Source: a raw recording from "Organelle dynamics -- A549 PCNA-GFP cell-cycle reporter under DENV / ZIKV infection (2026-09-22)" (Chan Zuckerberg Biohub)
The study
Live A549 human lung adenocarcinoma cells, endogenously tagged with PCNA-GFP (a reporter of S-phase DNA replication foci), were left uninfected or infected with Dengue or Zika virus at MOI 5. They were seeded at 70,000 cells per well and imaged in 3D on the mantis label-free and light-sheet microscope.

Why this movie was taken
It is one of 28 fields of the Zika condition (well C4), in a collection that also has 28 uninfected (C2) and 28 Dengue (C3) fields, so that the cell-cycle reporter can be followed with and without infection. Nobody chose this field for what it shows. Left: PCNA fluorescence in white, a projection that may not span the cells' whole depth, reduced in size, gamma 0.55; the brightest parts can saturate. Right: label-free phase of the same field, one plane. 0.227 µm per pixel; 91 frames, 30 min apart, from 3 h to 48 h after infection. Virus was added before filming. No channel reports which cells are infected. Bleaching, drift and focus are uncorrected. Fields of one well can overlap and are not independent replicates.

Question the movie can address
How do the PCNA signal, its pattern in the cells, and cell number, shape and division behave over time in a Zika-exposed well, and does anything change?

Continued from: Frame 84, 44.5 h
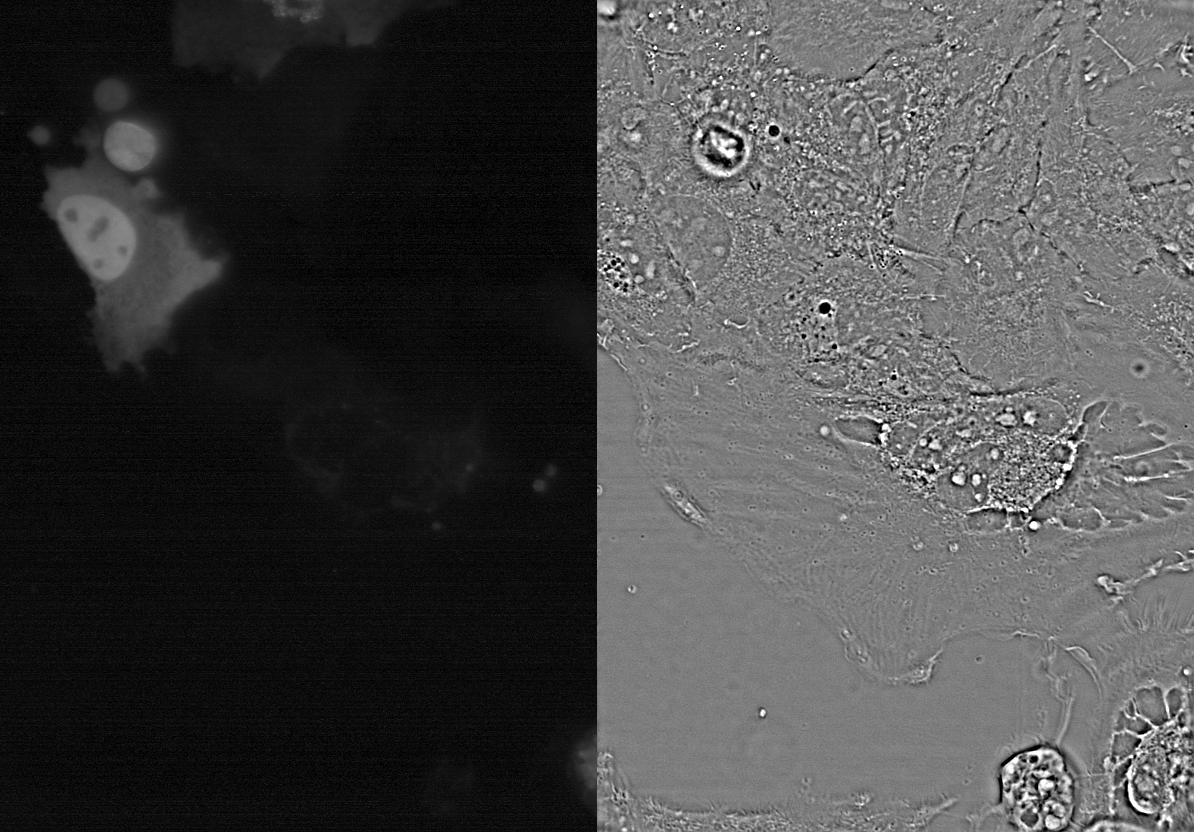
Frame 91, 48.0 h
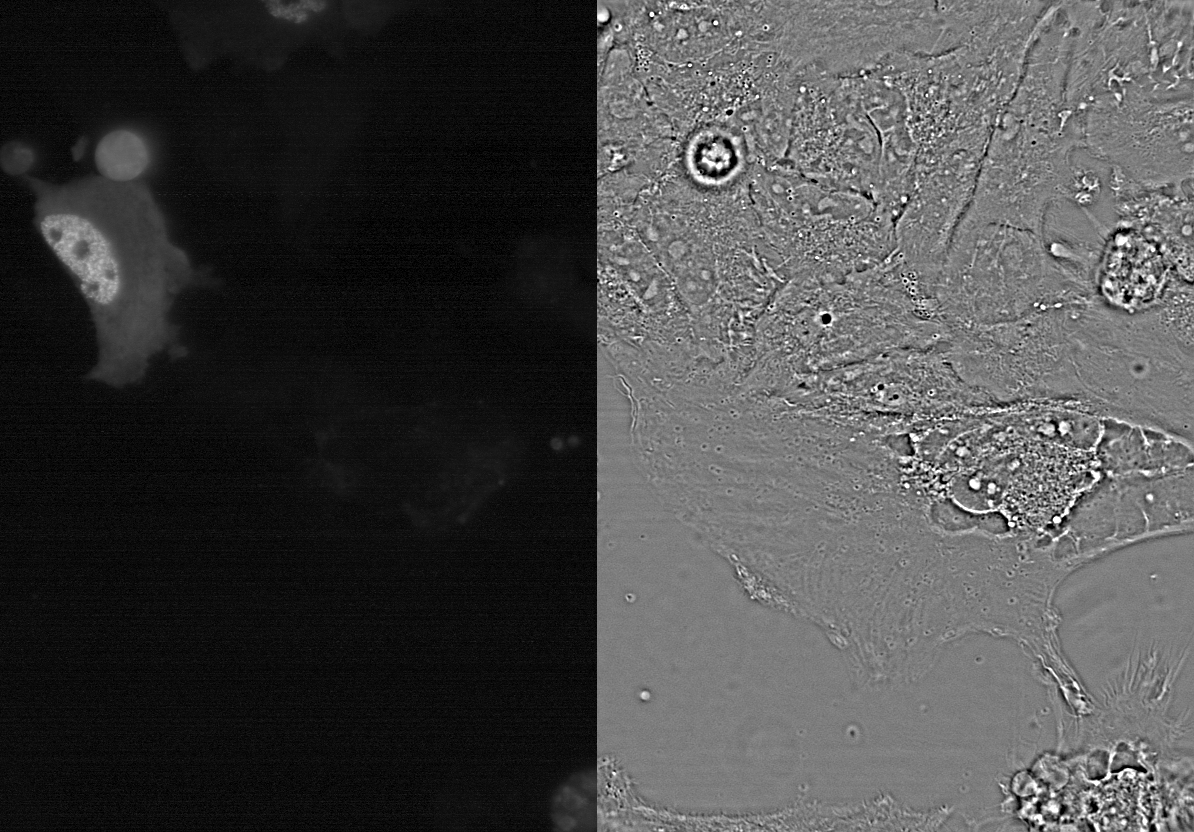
The surviving daughter of the 32 h division enters S phase: PCNA is smooth through 45.5 h, then loads into many foci around sharp nucleoli by 46.0 h, which stand out more by 47.0 h. Its G1 lasted about 13.5 h, longer than in the daughters of the 6 h division, but it was not a permanent arrest. Cytoplasmic PCNA remains. The descendant replicating at the upper edge keeps its foci. The dead sister's largest sphere still holds PCNA, so it has not lysed.

Death spreads among the neighbours. The contracted cell at the lower edge blebs at 46.0 h and breaks into a cluster of lobes by 46.5 h, strengthening the reading of death. The PCNA-bright body at the lower right edge is broken into bright spheres, probably another dying cell. A PCNA-dim spread cell at the upper right becomes a mass of large blebs at 46.5 h, then shrinks and stays granular without splitting, which fits apoptosis better than mitosis.

The strand-ringed cell coarsens and its clear spaces shrink as debris crowds it, yet part of its spaces and a thin lamella on retraction fibres persist at 48 h, so its death is not established. The large cell keeps similar spaces and stays spread, so they need not lead quickly to death. Replication and apparent death thus coexist at 48 h; Zika could contribute, but infection is unmarked.

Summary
PCNA clamps load onto replicating DNA and unload when copying ends, so focus patterns track S phase while most A549 cells here, dim for PCNA, are readable only in phase. One cell finished replication by 4.5 h and divided near 6 h. Its smooth neighbour, a different cell, stayed without foci until it entered S phase at 17.5 h. The two daughters of the 6 h division began S phase at 11.0 and 14.5 h, passed from fine through rim to coarse foci, finished at 25.5 and 26.0 h, and rounded together at about 28 h. The neighbour replicated until 30 h and divided at 32–33 h; one daughter died from 38.5 h, while the other began replication at 46 h. A descendant of the first pair began at 42 h. PCNA-dim cells rounded and re-spread as beaded bodies, several clearly daughter pairs, one sharing its lipid droplets. From about 25 h, the large spread cell's organelles clumped and smooth, bordered spaces opened around them; a lower cell followed from 39.5 h. Between 43 and 48 h, two or three more cells contracted, blebbed or fragmented.

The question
Partly. PCNA cycles through orderly S-phase patterns, becomes diffuse at mitosis and returns to nuclei over hours (3.0, 7.0, 18.5, 31.0 h). Three followed S phases lasted about 11.5, 12.5 and 14.5 h, within or close to the 12.5–15 h of three complete ones in an uninfected field, and new ones start at 42 and 46 h, so replication is neither generally blocked nor clearly slowed. About a dozen rounding-and-re-spreading episodes run to 44.5 h. What changes is late: organelle clumping and clear spaces from 25 h, then deaths from 38.5 h, with replication and dying cells together at 48.0 h. Three uninfected fields, compared at 25.5, 40.5 and 48 h, show crowding cells without such spaces, and another field of this Zika well shows many collapsed cells at 40.5 and 48 h. That fits a viral effect, but there is one well per condition and no infection marker, so no single cell's change can be assigned to Zika. Cell number was not counted, and movement across the field edges obscures it.

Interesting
1. Clear, strand-crossed spaces surround a compacted organelle zone in two cells that stay at least partly spread to 48 h; none was seen in the uninfected fields compared. They could be swollen ER, since Zika causes ER-derived vacuoles and paraptosis-like death in other cells (PMC6971992), or cytoplasm emptied as organelles are drawn inward, since Zika replication membranes cluster beside the nucleus in A549 cells (PMC13288479). The change is clear, its nature uncertain. Test with an ER marker and viral NS3 or dsRNA staining, and blind scoring against uninfected fields.

2. Sisters from the 32 h division diverge: one dies about 6 h after division, the other starts S phase after about 13.5 h. Inherited damage or unequal stress is possible. I am confident of the fates, not the cause. Test by tracking many sister pairs with p21, p53 and caspase reporters in all three conditions.

3. G1 lengths differ widely: about 5 and 8.5 h in the daughters born at 6 h, but about 14 h in two cells born at 28 and 32 h. Infection, crowding, repeated illumination or ordinary variation could explain this; the neighbour that stayed smooth from 3 to 17 h shows that long waits also occur early. Confidence in the times is good, in a trend low. Test by measuring mitosis-to-first-focus times by hour of birth in infected and uninfected wells.

